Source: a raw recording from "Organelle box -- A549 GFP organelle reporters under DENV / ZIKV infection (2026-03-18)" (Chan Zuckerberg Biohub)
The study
Live A549 human lung adenocarcinoma cells, each well carrying one of six GFP-tagged organelle markers, were imaged every 6 h on a spinning-disk confocal. Conditions were dengue virus, Zika virus and two uninfected replicate wells. With this marker the archive has 9 Zika, 9 dengue and 18 uninfected fields.

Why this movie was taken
It is one field of the Zika well (D6) in this systematic collection, not chosen for what it shows. Left: GFP-tagged RAB11A, a recycling endosome marker, as the archive's maximum projection, which may not span the full cell depth. Right: label-free phase, one plane, reconstructed from brightfield. Scale 0.353 µm per pixel. Only 4 frames, at 0, 6, 12 and 18 h after the first; filming began a few hours after virus was added, exact delay and dose not given. No channel reports which cells are infected. Cells can move, divide or detach unseen between frames. GFP is reduced in size, shown at gamma 0.7 with fixed contrast, and the brightest parts can saturate. Bleaching, drift and focus are uncorrected. Fields of one well may overlap and are not independent replicates.

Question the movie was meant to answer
Do the RAB11A signal (distribution, brightness) and the cells' shape, number or arrangement change over 18 h in the Zika-exposed well, and does any change differ from that in uninfected or dengue wells?

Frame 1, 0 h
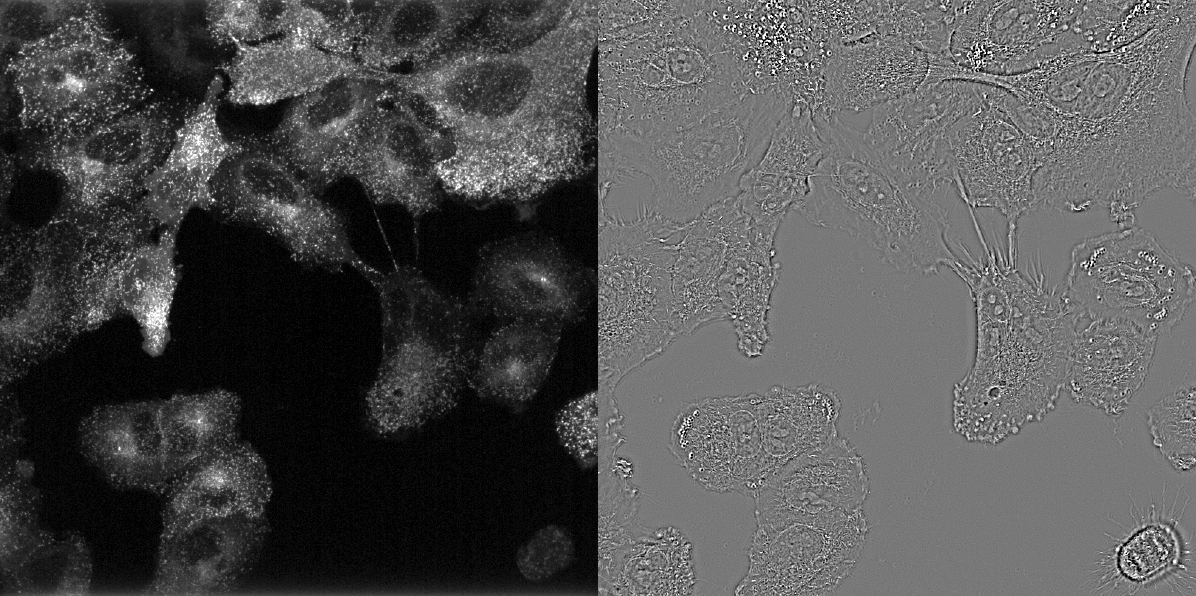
These A549 epithelial cells are running steady membrane recycling. RAB11A, a small GTPase, sits on recycling endosomes that gather near the centrosome and move along microtubules to return receptors and adhesion proteins to the surface. In several cells the GFP-RAB11A shows both pools: a bright juxtanuclear cluster, probably pericentrosomal, and scattered puncta that spare the nucleus. Other cells hold dense puncta toward a free edge, as in the large cell bordering the gap, which may reflect carriers delivered to a protruding margin. Brightness differs widely between neighbours, so expression level or cell thickness already varies before any time course.

The cells form a loose, subconfluent sheet with open substrate. One cell at the gap remains tied to its neighbours by thin strands, some carrying RAB11A puncta; these are probably retraction fibres or tethers left as the cells pulled apart. A compact, rounded cell ringed by radial fibres is either entering mitosis or detaching; one frame cannot decide.

Zika virus replicates on ER membranes and leaves through the secretory pathway, so infection could disturb RAB11A traffic or cell survival. Virus was added hours ago, but infected cells are unmarked and nothing here is clearly cytopathic. This is an early reference state, not a pre-infection baseline.

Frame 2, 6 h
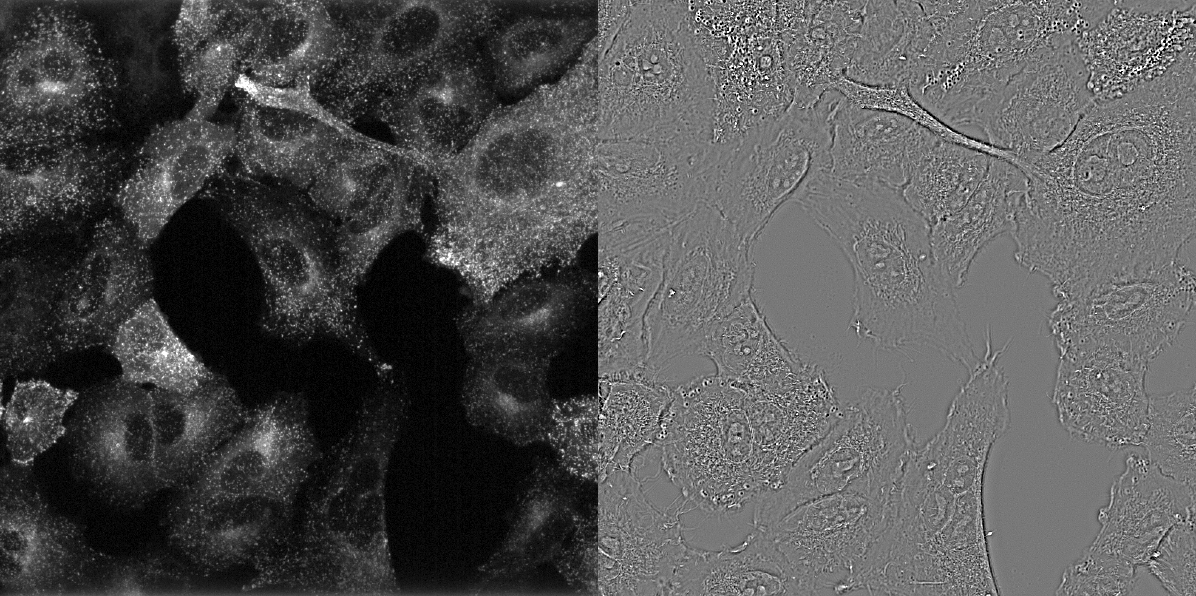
The cells are migrating and rejoining, roughly halving the open substrate, from about 30% to 15% of the field. The large RAB11A-rich cell has advanced into the gap and now meets the dimmer pair, with dense puncta still along the advancing edge. Behind it, a broad punctate lobe that was joined to the cell by a narrow bridge at 0 h, with no visible nucleus, has collapsed into a narrow strip ending in a very bright RAB11A tip. This probably is the cell's rear being drawn into a trailing tail as the body moves away. It supports the earlier idea of recycling carriers concentrated at a protruding margin, where they could resupply integrins, although cargo is unseen.

What appears to be the tethered cell has moved away toward the lower group. Its long strands are gone, but a narrow tail still meets a neighbour's extension at a small cluster of RAB11A puncta, which favours retraction fibres. On the other side of the gap, cells now bridge the sheet and the lower island.

The rounded cell is no longer visible. Flattened cells now lie nearby, so division and respreading is plausible, but arrivals or detachment also fit. Juxtanuclear RAB11A clusters persist in many cells, with no obvious widespread rounding or vacuolation, so nothing here points specifically to Zika.

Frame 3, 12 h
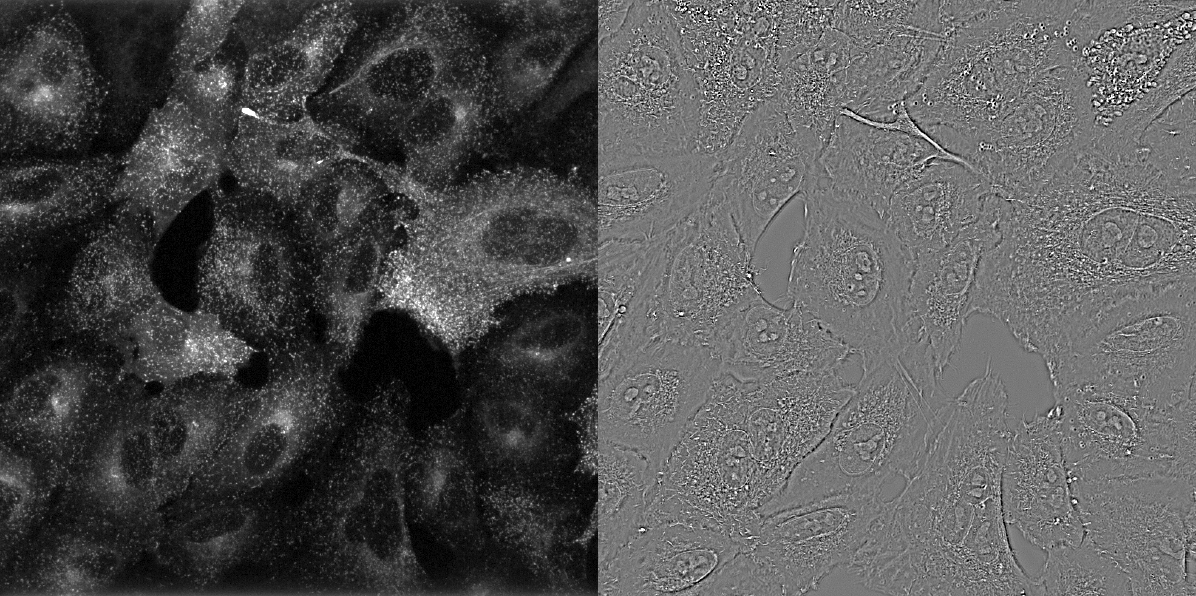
The cells keep spreading and migrating into the open substrate, so the sheet is approaching confluence: the left gap is now a small slit, and cells from the lower group have narrowed the right channel to a pocket. The large RAB11A-rich cell has shifted its body and nuclear region nearly 30 µm toward the pocket and withdrawn from its opposite side, where dimmer neighbours now lie. Its puncta crowd a broader front zone, strengthening the link between recycling carriers and the advancing margin, although local thickness could add brightness. A line splits the nuclear region into two halves, each with its own nucleolus-like body, as it already did less distinctly at 0 and 6 h, so the cell is probably binucleate. A second bright cell, beside the left slit, has extended with puncta near its leading edge.

The slender process persists but has thinned and branched in phase, and its bright far tip is now a compact RAB11A bulb. This fits a stretched tail still anchored at its far end, with membrane gathering there; a separate spindly cell overlying the sheet remains possible.

Juxtanuclear RAB11A clusters remain in many cells. One coarsely granular cell at the upper edge may be stressed, but it already looked so at 6 h. Continued spreading argues against widespread cytopathic damage, without excluding infection.

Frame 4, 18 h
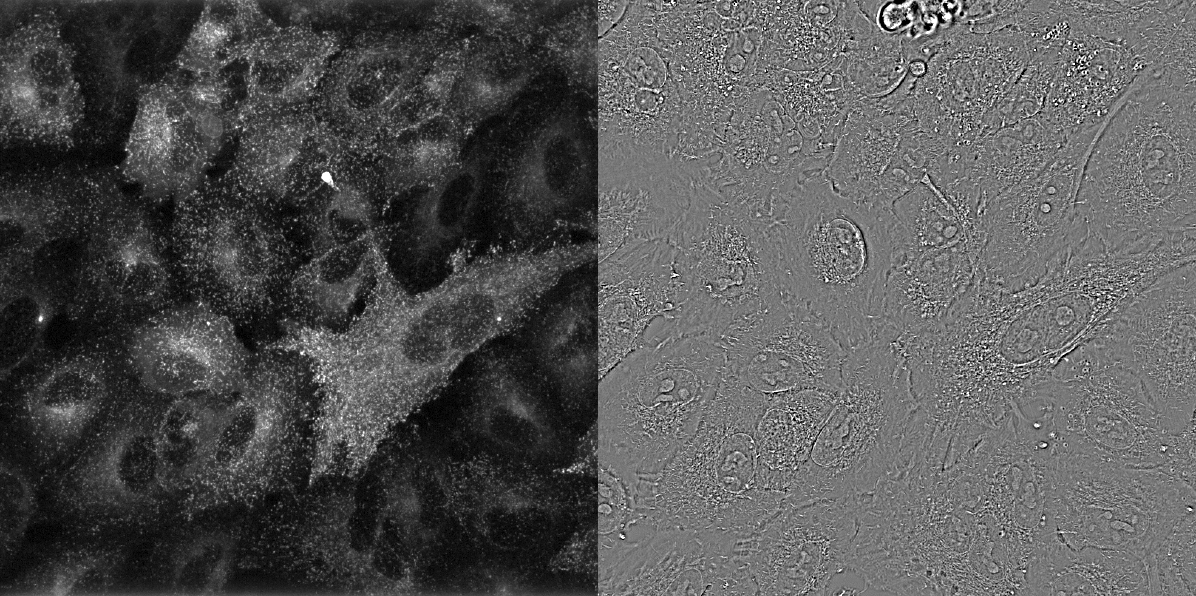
The epithelial cells have closed both main openings, so the sheet is now nearly continuous in phase. The large RAB11A-rich cell has led this on one side, moving its body, with the paired nuclear region, across the former pocket and becoming long and polarised, with a forked front. Its puncta still reach the front lobes but are spread more evenly through the cytoplasm, and the strong enrichment at the front has gone. Recycling carriers may be less concentrated because the free edge has gone, though a thinner front would also look dimmer.

The slender process has shortened toward this cell, carrying its bright RAB11A bulb about 37 µm closer. The bulb formed while the tail was still extended, so recoil did not create it; the shift favours a tail released from its anchor and drawn in with membrane already gathered at its tip, although a separate cell remnant remains possible.

A refractile, blebbed cluster at the upper edge is probably a dying cell or its debris lying over the sheet. It is unlikely to be the granular cell seen earlier: a cell with coarse granules still lies near that cell's place, some 75 µm away, and now looks spread and less granular. Elsewhere, juxtanuclear clusters persist and most cells stay spread. One possible death cannot be assigned to Zika.

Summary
RAB11A marks recycling endosomes, which carry internalised receptors and adhesion proteins back to the cell surface. These A549 cells kept a juxtanuclear, probably pericentrosomal, pool and scattered peripheral puncta throughout, while they turned a loose sheet into a nearly continuous one. At 0 h, wide openings separated the main sheet from smaller groups, and strands tied one cell to its neighbours. By 6 h the groups had largely joined, and the rounded cell seen earlier was no longer recognisable. By 12 h mainly a slit and a pocket remained, and by 18 h both had closed.

The large RAB11A-rich cell had dense puncta along its free margin from 0 to 12 h. As it elongated across the closing pocket by 18 h, the puncta became more even, fitting carrier delivery to a protruding edge that eased on contact; thinning could look similar. Behind it, a broad lobe collapsed by 6 h into a tail with a bright RAB11A tip, which was compact by 12 h and drawn toward the cell by 18 h. A blebbed cluster at 18 h is probably one dying cell or its debris.

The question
Partly. Cell arrangement changed clearly: cells spread, migrated and closed the openings, with open substrate falling from about 30% of the field to 15%, 2% and almost none, at a similar pace in the first two intervals. Cell number probably rose within the field, but division and immigration cannot be separated. RAB11A distribution changed mainly in individual cells, most clearly in the large cell between 12 and 18 h, and the juxtanuclear pools persisted. Mean signal over cell-covered area was about a fifth lower by 12 h and partly recovered by 18 h, while the whole-field mean rose slightly as cells filled it. Spreading, turnover of cells in the field, bleaching or focus could explain this.

Nothing here is distinctive of Zika. Three uninfected fields also closed their gaps over 18 h (from 40 to 10%, 28 to 0% and 29 to 3% open); a dengue field and another Zika field began nearer confluence and filled in too. The brightest RAB11A signal fell in all of these fields, and the other Zika field did not share the fall in typical signal. So few fields, from unreplicated virus wells, could miss a modest effect, and infected cells are unmarked. Limited death would not exclude infection: in other work, wild-type A549 confluency was unaffected six days after low-dose Zika (PMC7349056).

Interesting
1. The large cell probably has two nuclei: a line divides paired nucleolus-like bodies from 0 h onward, most clearly at 12 h. The state therefore predates filming, and an uninfected field also holds a cell with several nuclei. Failed cytokinesis or cell fusion could explain it. RAB11A depletion raises multinucleation in HeLa cells, but GFP-RAB11A rescues that defect (PMC12395799), so the tag need not be to blame. I am fairly sure of two nuclei and unsure of the cause. Nuclear and membrane labels, filmed every few minutes, would test this.

2. The slender process starts as a bridge to a broad lobe at 0 h, is a tail with a bright tip by 6 h, thins by 12 h and is shorter at 18 h. Membrane may gather at the anchored end of a retracting rear before release, or the bulb may be a cell remnant. I am fairly sure of the sequence but not of the bulb's origin. Rapid imaging with a membrane dye, then laser cutting of similar tails, would help.

3. In the lower-left group at 18 h, RAB11A puncta surround a rounded, granular region. It sits where the second of two adjoining cells had its nucleus at 12 h, so it is most simply that cell's nucleus, altered or obscured by organelles; an engulfed body or a viral replication zone is less likely. My confidence is low. DNA, viral envelope and double-stranded RNA staining, compared with uninfected cells, would distinguish these.

